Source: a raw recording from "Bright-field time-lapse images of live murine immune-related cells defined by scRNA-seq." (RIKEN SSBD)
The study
The depositors filmed single live mouse cells, isolated them with an automated cell picker and profiled them by single-cell RNA sequencing, which gave each cell its type. One set covers three cell lines (T cell, leukemia, hematopoietic progenitor), the other primary blood CD4+ T, CD8+ T and B cells.

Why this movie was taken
It is one of many single-cell recordings pairing label-free appearance over time with a sequencing-defined type; it was not chosen for any event and may be uneventful. This cell was typed as the leukemia line; the lines were imaged as a mixture (inferred from the file name). Single panel, greyscale transmitted light, one focal plane, Nikon Ti2-E, 20x objective. Brightness is optical contrast and depends on focus; there is no reporter, and the record names no structures in the frames. 30 frames, 1 min apart, 0 to 29 min. Field 32 x 32 µm, enlarged 4x (bicubic) to 0.08 µm per pixel, with fixed contrast. The crop appears re-centred on the cell in each frame (inferred), so travel cannot be read. No treatment is recorded; medium, temperature and substrate are unknown.

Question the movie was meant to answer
What do this cell's outline, internal texture and surroundings look like over 29 min, and do they change?

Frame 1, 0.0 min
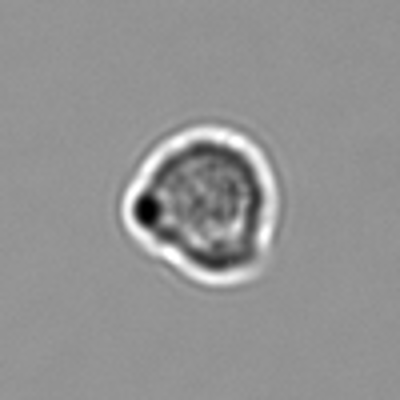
The system is one mouse leukemia-line cell, a blood-cell type that grows in suspension without needing neighbours or a fixed shape. Its outline is set by the actomyosin cortex, a thin contractile layer under the plasma membrane, working against cytoplasmic pressure. Where the cortex weakens or detaches, the membrane can bulge as a bleb; where actin polymerises, it can push out a protrusion. In leukemia cells generally, a large nucleus fills most of the cell inside a thin rim of cytoplasm. With no label, contrast comes from refraction, so the movie tests whether shape and internal texture hold steady over half an hour in a cell whose identity was read from its RNA.

At the start the cell is alone, about 10 µm across, with a continuous, mostly sharp boundary and a finely mottled interior, suggesting an intact membrane and no obvious swelling or collapse. The cell is not a relaxed sphere: one side is drawn into a blunt corner, and beyond a shallow concavity a second, fainter-rimmed corner bulges roughly a third of the way around the margin. Cortical tension or adhesion is probably uneven, and the faint corner may be a small protrusion already under way. A compact, strongly refracting body about 2 µm wide sits in the first corner. It could be a lipid droplet, a dense vesicle, a small bleb or attached debris; one frame cannot decide. Nuclear edges are not resolved.

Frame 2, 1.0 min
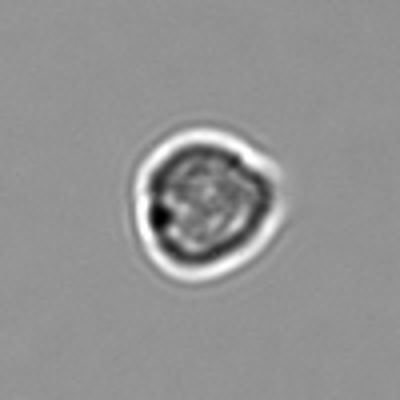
The cell is actively reshaping its cortex: within a minute it pulled in both corners and smoothed out the concavity between them, while the side opposite the refractile body now pushes out a broad new corner with a shallow notch next to it. The fainter of the two old corners withdrew by more than 1 µm. Overall size is about the same, so this looks like redistribution of cytoplasm rather than swelling. Probably actomyosin contracted where the corners were while actin polymerisation, or pressure against a weaker cortex, advanced the other side. The advancing edge has a fainter, more diffuse rim, as a thin protrusion might, although local tilt or focus could give the same look.

The refractile body stays on the same side, so simple in-plane rotation does not explain the change. It moved inward with the retracting margin and now lies flush with the outline, looking slightly smaller and more angular. That favours a body inside the cell or firmly bound to it over loose debris; a shrinking bleb remains possible. The interior mottling has also rearranged, but single organelles cannot be followed at this interval.

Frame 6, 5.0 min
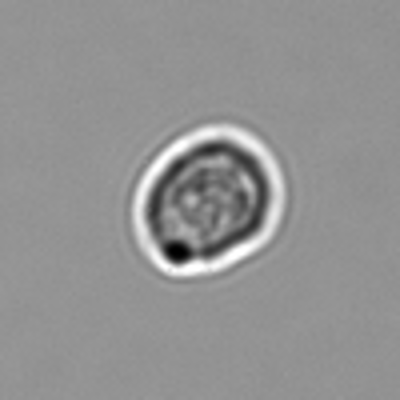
The cell keeps remodelling its cortex in short, local episodes. The advancing corner seen at 1 min rounded up within a minute, other corners and a flattened side came and went, and the cell is now a smooth oval with one shallow indentation. Overall size barely changes, which fits actomyosin tension shifting from place to place under roughly constant volume. No protrusion has lasted long enough to show a stable front.

The refractile body is more persistent. It slid along the margin by roughly 40° over four minutes, always in the same direction, and now sits beside the new indentation. Whole-cell rotation or cortical flow could carry it; the shape changes need local remodelling as well. It remains about 2 µm wide, so the slight shrinkage noted at 1 min was not a trend and a retracting bleb is less likely. A dense inclusion or firmly attached particle fits better.

A rounded mottled region, set away from the body, is now clearer and may be the nucleus.

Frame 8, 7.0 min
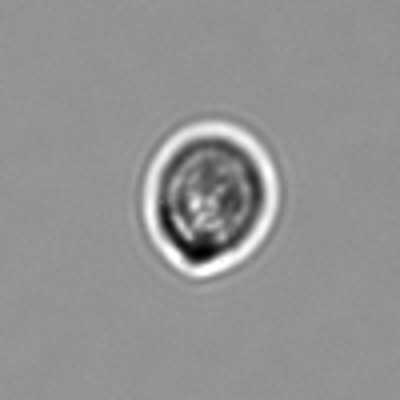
The cell briefly put out another corner and then retracted it, again without keeping a stable front, and it appears to have turned as it did so. At 6 min the indentation had filled out and a corner with a faint rim pushed out about a third of the way around the margin from the refractile body. By 7 min that corner was gone and the cell had become a compact teardrop, with its point at the body. Local actin-driven extension followed by cortical contraction probably explains the corner. The outline covers about a tenth less area, which could mean the cell became taller rather than losing volume.

The body shifted about 10° back along the margin by 6 min, then about 35° forward by 7 min, so the one-way sliding noted at 5 min has not continued. The long axis of the outline swung by about the same angle between 6 and 7 min, which favours a partial turn of the whole cell over the body sliding alone; the interior texture is too changeable to confirm it. The body now looks like a wedge in the tip, continuous with a dense band along one flank. It may have been compressed, turned or joined by dense cytoplasm; a tilt or focus change could also spread its contrast. A body in a narrowed pole recalls the uropod, the rear of a migrating leukocyte, but without readable travel that is only a guess.

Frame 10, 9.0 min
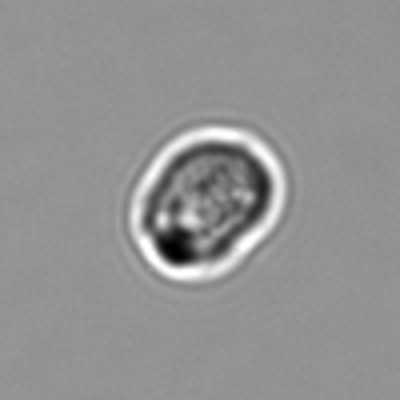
The cell pushed out a small, short-lived protrusion beside its pointed pole, then widened that pole into a blunt lobe. At 8 min a faint, rounded bulge about 2 µm across broke the sharp outline; by 9 min it was gone as a separate structure and the cell was a longer oval, with shallow indentations setting off the lobe. A bleb, where pressure lifts membrane off a weakened cortex, would fit this timing; a thin actin-driven sheet is also possible. Cytoplasm probably then flowed into the pole as the cortex behind it tightened.

By 8 min the outline and the refractile body had both swung back by about 30°, undoing the turn seen at 7 min. The body stood apart from the margin at 8 min, compact and round, then lay against it inside the lobe. This favours a mobile inclusion carried by cytoplasm, although a particle on the cell's upper or lower surface would project the same way. The flanking band from 7 min has disappeared, so it was not a lasting part of the body. Protrusion at this pole also weakens the uropod guess.

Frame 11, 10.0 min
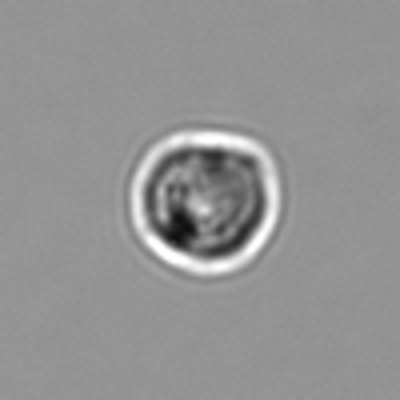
The cell pulled its lobe back in and rounded up, so this extension, like the earlier ones, gave way within a minute or two. The long oval is now nearly circular: the two indentations that set off the lobe are gone, the margin there is a flattened side, and a slight corner remains at the far pole. Actomyosin tension probably drove the cytoplasm back into the cell body. The outline covers about the same area or slightly less, so there is no sign of swelling.

The refractile body moved inward by about 1 µm with the retracting margin and now reaches from the flattened side toward the interior as an irregular wedge. Following the margin in both directions fits an inclusion or a firmly bound particle, without separating them.

A thin arc now runs parallel to the margin opposite the body, enclosing a smoother region. It may be the nuclear edge beneath a narrow cytoplasmic rim, although rounding could also have shifted the focal plane through the cell.

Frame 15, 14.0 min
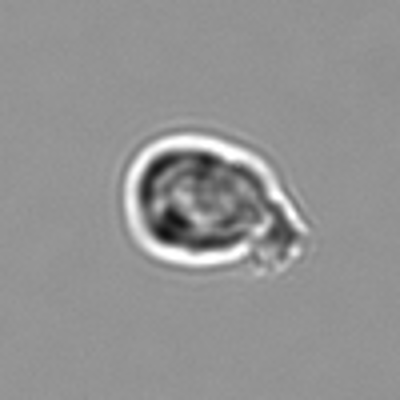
The cell has pushed out its largest protrusion yet, a ragged lobe reaching about 4 µm beyond the body within the last minute. Its irregular, beaded edge and faint contrast suggest a thin, ruffling, actin-driven sheet more than a smooth pressure bleb, though a collapsing bleb or local membrane damage could also look ragged. The body tapers into it along one straight flank, so attached debris is less likely. The rest of the cell keeps a sharp rim and has narrowed slightly, without general swelling or collapse.

This side was already restless: its rim was uneven at 11 min and notched at 12 min, then nearly smooth as the cell rounded at 13 min. The cortex there was probably remodelling before the protrusion formed.

The refractile body left the margin at 11 min, returned to a corner at 12 min, and now looks split into two streaks toward the far end from the protrusion. Such movement favours an inclusion, possibly a cluster. Front-rear polarity is possible, but one frame cannot establish it.

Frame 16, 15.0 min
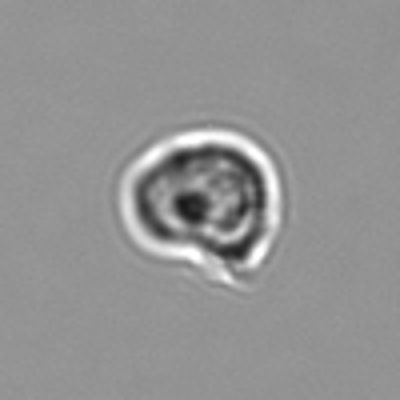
The cell has drawn most of the ragged lobe back within a minute, but a remnant persists. A faint, tapered flap about 3 µm long still projects from nearly the same side, beside a blunt corner filled with dense cytoplasm. The beaded edge has given way to a smooth streak, as a thin actin-rich sheet might look when folding or seen partly edge-on, though a collapsing bleb remains possible. The protrusion sits about 40° farther around the margin, so the cell may have turned or a new patch of cortex may have advanced. The rest of the rim is intact and the body has rounded up without swelling or collapsing, making lasting membrane damage less likely.

The refractile body now lies about 2 µm farther inward as a single compact mass. The two streaks at 14 min were therefore probably not a lasting split, and its departure from the far pole weakens the front-rear polarity idea. A curved edge behind the protrusion may bound the nucleus, with cytoplasm gathered ahead of it.

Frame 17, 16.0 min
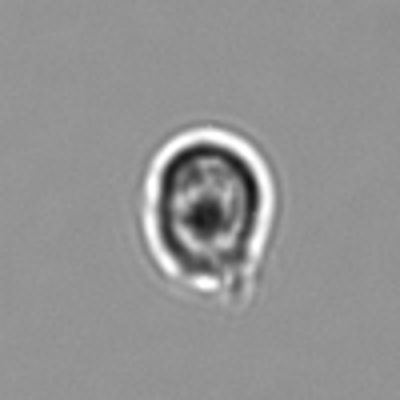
The cell's long axis has swung into line with its protrusion, turning the wide, notched body into a smooth egg. The cell is about 1 µm narrower across its new axis and hardly longer, so cortical tension along the flanks probably pushed cytoplasm toward that pole. The protrusion has held its place since 15 min, about 40° from where the ragged lobe appeared at 14 min; this side has now been active for three frames, longer than any earlier extension. The outline covers slightly less area, perhaps because the cell became taller.

The single flap has been replaced by a short, faint projection about 2 µm wide, with two pale edges around a darker core, and the sharp rim is interrupted there. This fits a ruffle folding and reforming from a persistently weak or actin-rich patch of cortex; a small bleb remains possible. Some axis is plausible again, but the pole is not advancing steadily.

The refractile body moved about 1 µm farther inward and now lies near the cell's centre, clear of the margin all round, with softer edges. An internal inclusion fits well, although a particle above or below the cell is not excluded. The curved edge suggested as nuclear at 15 min cannot be followed confidently.

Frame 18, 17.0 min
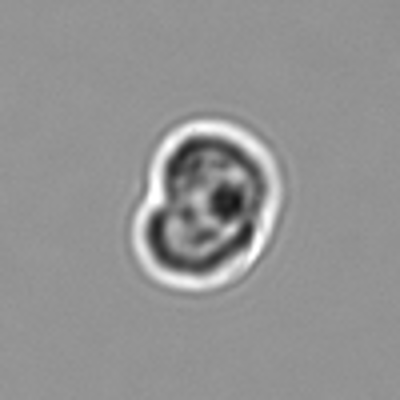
The cell has replaced its thin projection with a broad, smooth lobe, so the unstable side now holds thick cytoplasm rather than a ruffling sheet. The lobe bulges about 1-2 µm beyond the earlier outline, centred some 35° farther around the margin than the old projection, and a sharp cleft sets it off on one flank. Local contraction at the cleft probably squeezed cytoplasm into a region with weaker cortex, although a large bleb or a turn of the cell could give a similar outline. The outline covers about 14% more area, which could simply mean flattening. The cleft is one-sided, so nothing here indicates division.

The rim has closed again except for a doubled, oblique streak on the flank opposite the cleft, perhaps a remnant of the projection folded against the body. This further weakens the membrane-damage reading.

The refractile body moved about 3 µm, away from the cleft and toward the opposite flank, and is compact and sharper-edged again. Displacement by internal flow fits, as does rotation. Two smaller dense patches now lie in or near the lobe; they may be organelles carried in.

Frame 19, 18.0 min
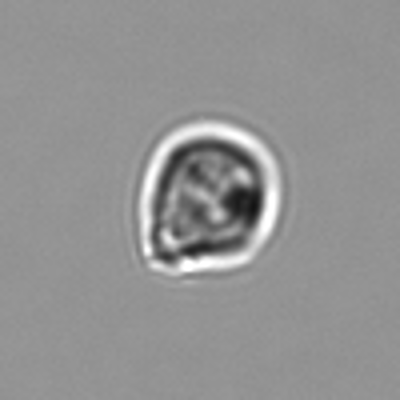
The cell has pulled its broad lobe back within a minute, so even this thick, cytoplasm-filled extension was temporary. The cleft has gone and its flank now runs smoothly, while the end of the lobe has flattened, shortening the cell by about 1 µm. Probably the cortex rebuilt and contracted over the lobe, returning cytoplasm to the body, as in bleb retraction; a turn of the cell could contribute. The smaller outline may mean a taller cell rather than lost volume.

Where the flattened side meets the former cleft flank, a small corner keeps an uneven, beaded edge. Membrane wrinkling as the lobe emptied would fit, as would a new ruffle. This corner lies about 100° around the margin from where the ragged lobe appeared at 14 min, so the restless site has drifted in one sense over four minutes rather than staying at a fixed pole. The doubled streak on the other flank is no longer distinct.

The refractile body moved another 1 µm or so outward and now merges with the dark inner margin, suggesting that displacement toward this flank continued. The smaller dense patches cannot be matched confidently.

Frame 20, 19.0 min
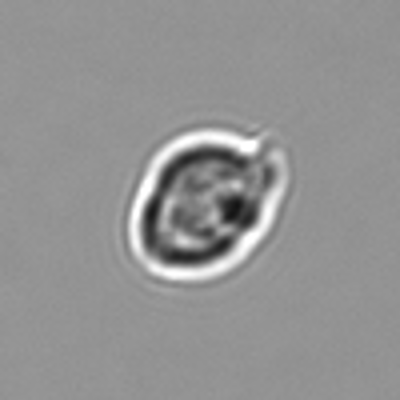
The cell has switched the site of its activity: it rounded off the restless, beaded corner and opened a new protrusion on nearly the opposite side. The new extension is a faint-rimmed lobe about 2-3 µm wide, and the sharp outline breaks where it meets one flank, with a thin spur projecting there. A fresh actin-driven ruffle fits, as does a bleb through locally weakened cortex. The cell has lengthened along this axis and narrowed slightly, with a shallow indentation on each flank, so contraction there may be pushing cytoplasm toward both ends.

The refractile body stayed on the same side and moved inward by less than 1 µm. A half-turn of the cell in the plane therefore does not explain the switch, assuming the body is not drifting independently. This weakens the earlier idea of one persistently restless pole and of a stable front-rear axis. The body's outer part now looks less dense than its core, so it may be a cluster, or overlap dense cytoplasm at the margin.

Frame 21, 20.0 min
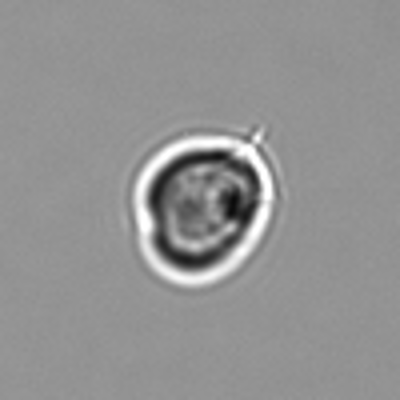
The cell has withdrawn the new lobe within a minute and closed its sharp rim across that side, so this extension was as short-lived as those before it. The margin there came in by about 1-1.5 µm and the cell is now a shorter, rounder oval, probably because the cortex rebuilt and contracted over the lobe, whether it began as a bleb or a ruffle. The thin spur outlasted the lobe: it still projects just over 1 µm from a small corner, as a retraction fibre, filopodium or leftover membrane fold might.

The indentation on the body's flank has smoothed out, while the opposite flank now has a sharper notch farther from the spur, so local contraction probably shifted or began anew there.

The refractile body barely moved as the lobe emptied, though it looks narrower and more elongated. A curved inner edge, clearer now around the end away from the spur, again suggests a nuclear boundary, but focus could produce it.

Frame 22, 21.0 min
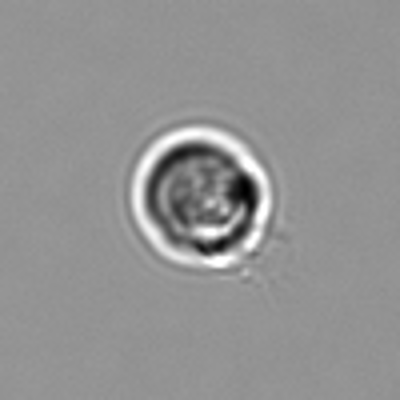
The cell has rounded up further, to its smallest outline so far, and moved its activity to a new patch of cortex. The old spur is gone and the notch on the flank opposite the refractile body has filled out. About a quarter of the way around the margin, the sharp rim is now broken, with faint strands and beads reaching about 2-3 µm beyond it. A thin ruffling sheet or fine filopodia would fit, as would a lobe already collapsing between frames. Local membrane damage is possible, but earlier gaps closed quickly and the rest of the rim is intact. The outline covers about 7% less area than a minute ago, which could mean a taller, rounder cell rather than lost volume.

The refractile body stayed on its own side, so in-plane rotation probably did not carry the spur to the new site. The body moved outward by about 1 µm and merges with the dark inner margin beside a shallow new indentation, so its reach is hard to judge.

The curved inner edge persists and is stronger near the new site, with dense patches outside it. That modestly supports a nuclear boundary with cytoplasm gathered beneath the cortex, though focus could exaggerate it.

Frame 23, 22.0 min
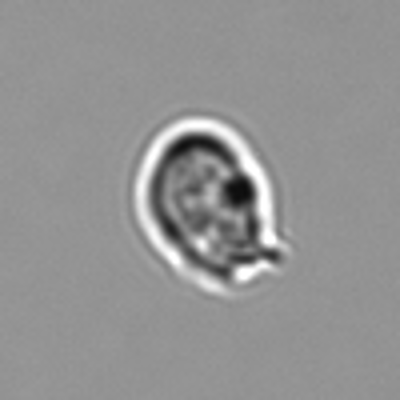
The cell has pushed its body into the patch of cortex that was ruffling a minute ago, turning a near-circle into a tapered oval about 2-3 µm longer but no narrower. The outline covers about a fifth more area, so the cell probably flattened from a tall, rounded shape as it extended; one focal plane cannot exclude some gain in volume. Thin activity gave way to a thicker extension, as from 16 to 17 min, though that lobe formed beside the thin projection. Probably actin remodelling weakened or advanced the cortex there and cytoplasm moved in; nothing shows that the flanks squeezed it. The faint strands are gone. The pole now ends in two points, a tapering corner and a stubby dense spike about 2 µm long, with a concave edge between them; a folded sheet or partly collapsed bleb could leave that shape. Continued extension makes the collapsing-lobe and membrane-damage readings of 21 min less likely.

The refractile body hardly moved, but is again compact, round and distinct from the margin, so its earlier spread was probably overlap with dense cytoplasm or focus.

The bright inner crescent near this pole has vanished, and mottling extends into the taper. The nucleus may have deformed, but the boundary reading is weaker.

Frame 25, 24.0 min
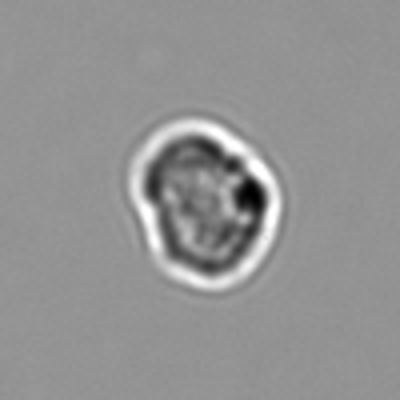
The cell lengthened once more at its tapered pole, then pulled it in and sealed the cortex. At 23 min it reached its greatest length so far, about 1 µm longer than at 22 min; the two points had merged into one blunt tip, with dense cytoplasm reaching a broken rim and faint wisps just beyond it. By 24 min the cell was about 1 µm shorter and slightly wider across the refractile body, with a continuous rim. Cortical contraction probably drove cytoplasm back into the body. This site stayed active for three frames, less than the drifting activity from 14 to 18 min, so activity can linger without becoming a stable front. The clean closure again argues against membrane damage.

A new shallow indentation opposite the refractile body suggests that contraction has moved to that flank.

The refractile body shifted outward by about 1 µm and now fills a bulging margin. A separate dense spot about 1 µm wide lies beside it, perhaps an organelle, a piece of a cluster or a cortical fold. At 23 min a rounded mottled region occupied the broad end, as a nucleus excluded from the taper might, but its edge is unclear again.

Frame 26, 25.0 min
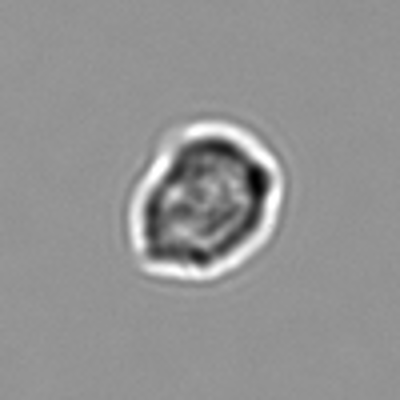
The cell shifted its cortical activity again, drawing in one patch of margin while filling out the flank beside it into a corner. The indentation opposite the refractile body has moved about an eighth of the way around the margin, and the flank it left now bulges out by roughly 1-2 µm and meets a newly flattened side. Actomyosin contraction at the new indentation probably displaced cytoplasm into that flank. The rim is faint and broken beside the indentation, as a small ruffle or collapsing bleb might look, but nothing projects far. The cell kept about the same length and width, but its long axis swung by about 50°, without swelling.

The refractile body slid about 1 µm along the margin, only some 10° and in the opposite sense to the axis and the indentation. The deformation therefore passed around the cell rather than the cell turning as a whole. The body now looks flattened in a blunt corner, perhaps pressed against the cortex or turned. The neighbouring dense spot is no longer separate; another at the end of the flattened side cannot be matched to it. A pale inner line again parallels one flank, weakly suggesting a nuclear edge.

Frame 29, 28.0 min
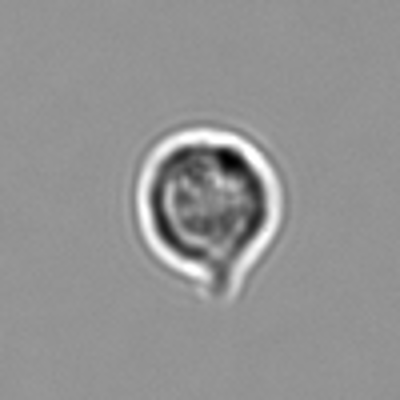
The cell smoothed its outline into a simple oval, then pushed out a different kind of extension: one narrow stalk from a body that is now nearly circular. At 26 min it was an elongated oval with a notched flank and a tapering pole. By 27 min both had smoothed out beneath a nearly continuous rim, as more even cortical tension would produce, though the cell was still longer than wide. By 28 min a stalk about 2-3 µm long projected from close to the former taper, with a dense core continuous with the cytoplasm. A local cortical opening, squeezed by contraction at its neck, fits, as does actin-driven extension or a tail held by adhesion. Its faint end could be thin membrane or lie out of focus.

The refractile body slid roughly 40° along the margin, half of it in the first minute, and now lies about 140° from the stalk, flattened against the cortex. In that first minute outline and interior mottling turned about 15° the same way, so partial rotation of the cell probably carried it. From 27 to 28 min the mottling kept its orientation while the body moved another 10°, so it also slid past the rest of the cell. The pale inner arc persists at 27 and 28 min, modestly strengthening the nuclear-boundary reading, although a rounder cell also refracts more symmetrically.

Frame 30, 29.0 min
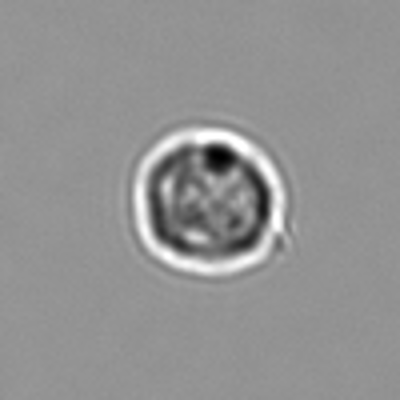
The cell has drawn in its stalk within a minute and closed the cortex at its base, ending the movie nearly circular with slightly flattened sides. Cortical contraction probably returned the dense core to the cell body, and the quick loss makes a firmly anchored adhesive tail less likely. A faint spur just over 1 µm long now projects roughly 50° around the margin. It may be a new filopodium or ruffle, or a displaced stalk remnant. The refractile body slid only about 15° in the same direction, so modest whole-cell rotation alone would not carry the stalk there.

The refractile body is compact and rounded again, so its flattening at 28 min was temporary. The pale inner arc has broken into two short segments, weakening the nuclear-boundary reading.

Over 29 minutes, this cell kept remodelling its cortex without a lasting front, clear swelling, collapse or division. That activity suggests a living cell, but the inclusion's identity remains unresolved.

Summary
The cell's shape is a contest between an actomyosin cortex under the membrane and the cytoplasm it encloses: patches of cortex weaken or polymerise actin and move out, then contraction pulls them back. This mechanism is known from other cells, where a bleb expands in about 10-30 s and retracts over 1-2 min [PMC4632591]; here only shape shows it, and whole events can fall between frames. The leukemia cell, about 10 µm across, began with two corners (0 min) and reshaped almost every minute. Small corners and lobes came and went until it rounded at 10 min. A ragged lobe reached about 4 µm at 14 min, and the active site then drifted about 100° around the margin as a flap, a narrow projection, a thick, cleft-bounded lobe (17 min) and a beaded corner (18 min). Activity switched to nearly the opposite side (19 min) and to a third patch, which ruffled at 21 min, filled into a two-pointed taper at 22 min and reached its greatest length at 23 min. The cell smoothed into an oval by 27 min, put out a stalk at 28 min and withdrew it, ending nearly circular with a faint spur at 29 min. A dense body about 2 µm wide persisted, moving between margin and interior.

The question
Partly answered. The outline clearly changes: compare the near-circles at 10 and 29 min with the cleft lobe at 17 min and the two-pointed taper at 22 min. These changes reversed, without collapse or division. The outline's area was smallest at 21 min, about a quarter larger by 23 min, and intermediate again at the end. Flattening could explain this, since blebbing cells generally keep their volume [PMC9337749], but one focal plane cannot show it. The interior stays mottled and keeps its dense body, but the mottling rearranges too fast to follow single organelles, and the nuclear edge is never secure. The surroundings stay empty of neighbours apart from the cell's own projections. Part of the body's sliding was probably rotation of the cell (25-26 min), but not all of it (27-28 min). Re-centring hides travel. Three other recordings of this line also show short-lived, ragged projections, so that behaviour is not peculiar to this cell; none of them shows a comparable large, compact dense body inside.

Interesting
1. Thin or ragged activity sometimes preceded a thicker lobe, at the same patch (21 to 22 min) or about 35° beside it (16 to 17 min); the lobe and spur at 19-20 min did not. In other cells, sites with filopodia or microspikes bleb more often [PMC9337749]. Actin remodelling may weaken the cortex before cytoplasm fills it. Confidence is low. Imaging F-actin, myosin and membrane every few seconds, then inhibiting Arp2/3 or myosin II, would separate ruffles from blebs.

2. The dense body kept its identity while moving from the margin (0 min) to near the centre (16 min) and back (29 min), and it never projected beyond the rim. In another recording of this line, an attached object about as wide stood outside the outline throughout. It is probably a mobile inclusion, such as a lipid droplet or dense vesicle; I am moderately confident that it is internal, and unsure of its identity. Lipid and lysosome dyes with z-stacks would test this, and would exclude a particle above or below the cell.

3. Active sites lasted from two to five frames, drifted or jumped, and never became a lasting front. This could be unguided polarity, or a response to weak adhesion or handling. T cells whose microtubules are disrupted likewise lose a stable front and rear and move by blebbing [PMC2808253], so weak microtubule control is another possibility. Two of the other recordings of this line kept activity mostly on one side for many frames, so the switching may vary between cells. Confidence is moderate for the pattern and low for the cause. Uncropped tracking on adhesive and non-adhesive surfaces, with and without chemoattractant, would distinguish these.

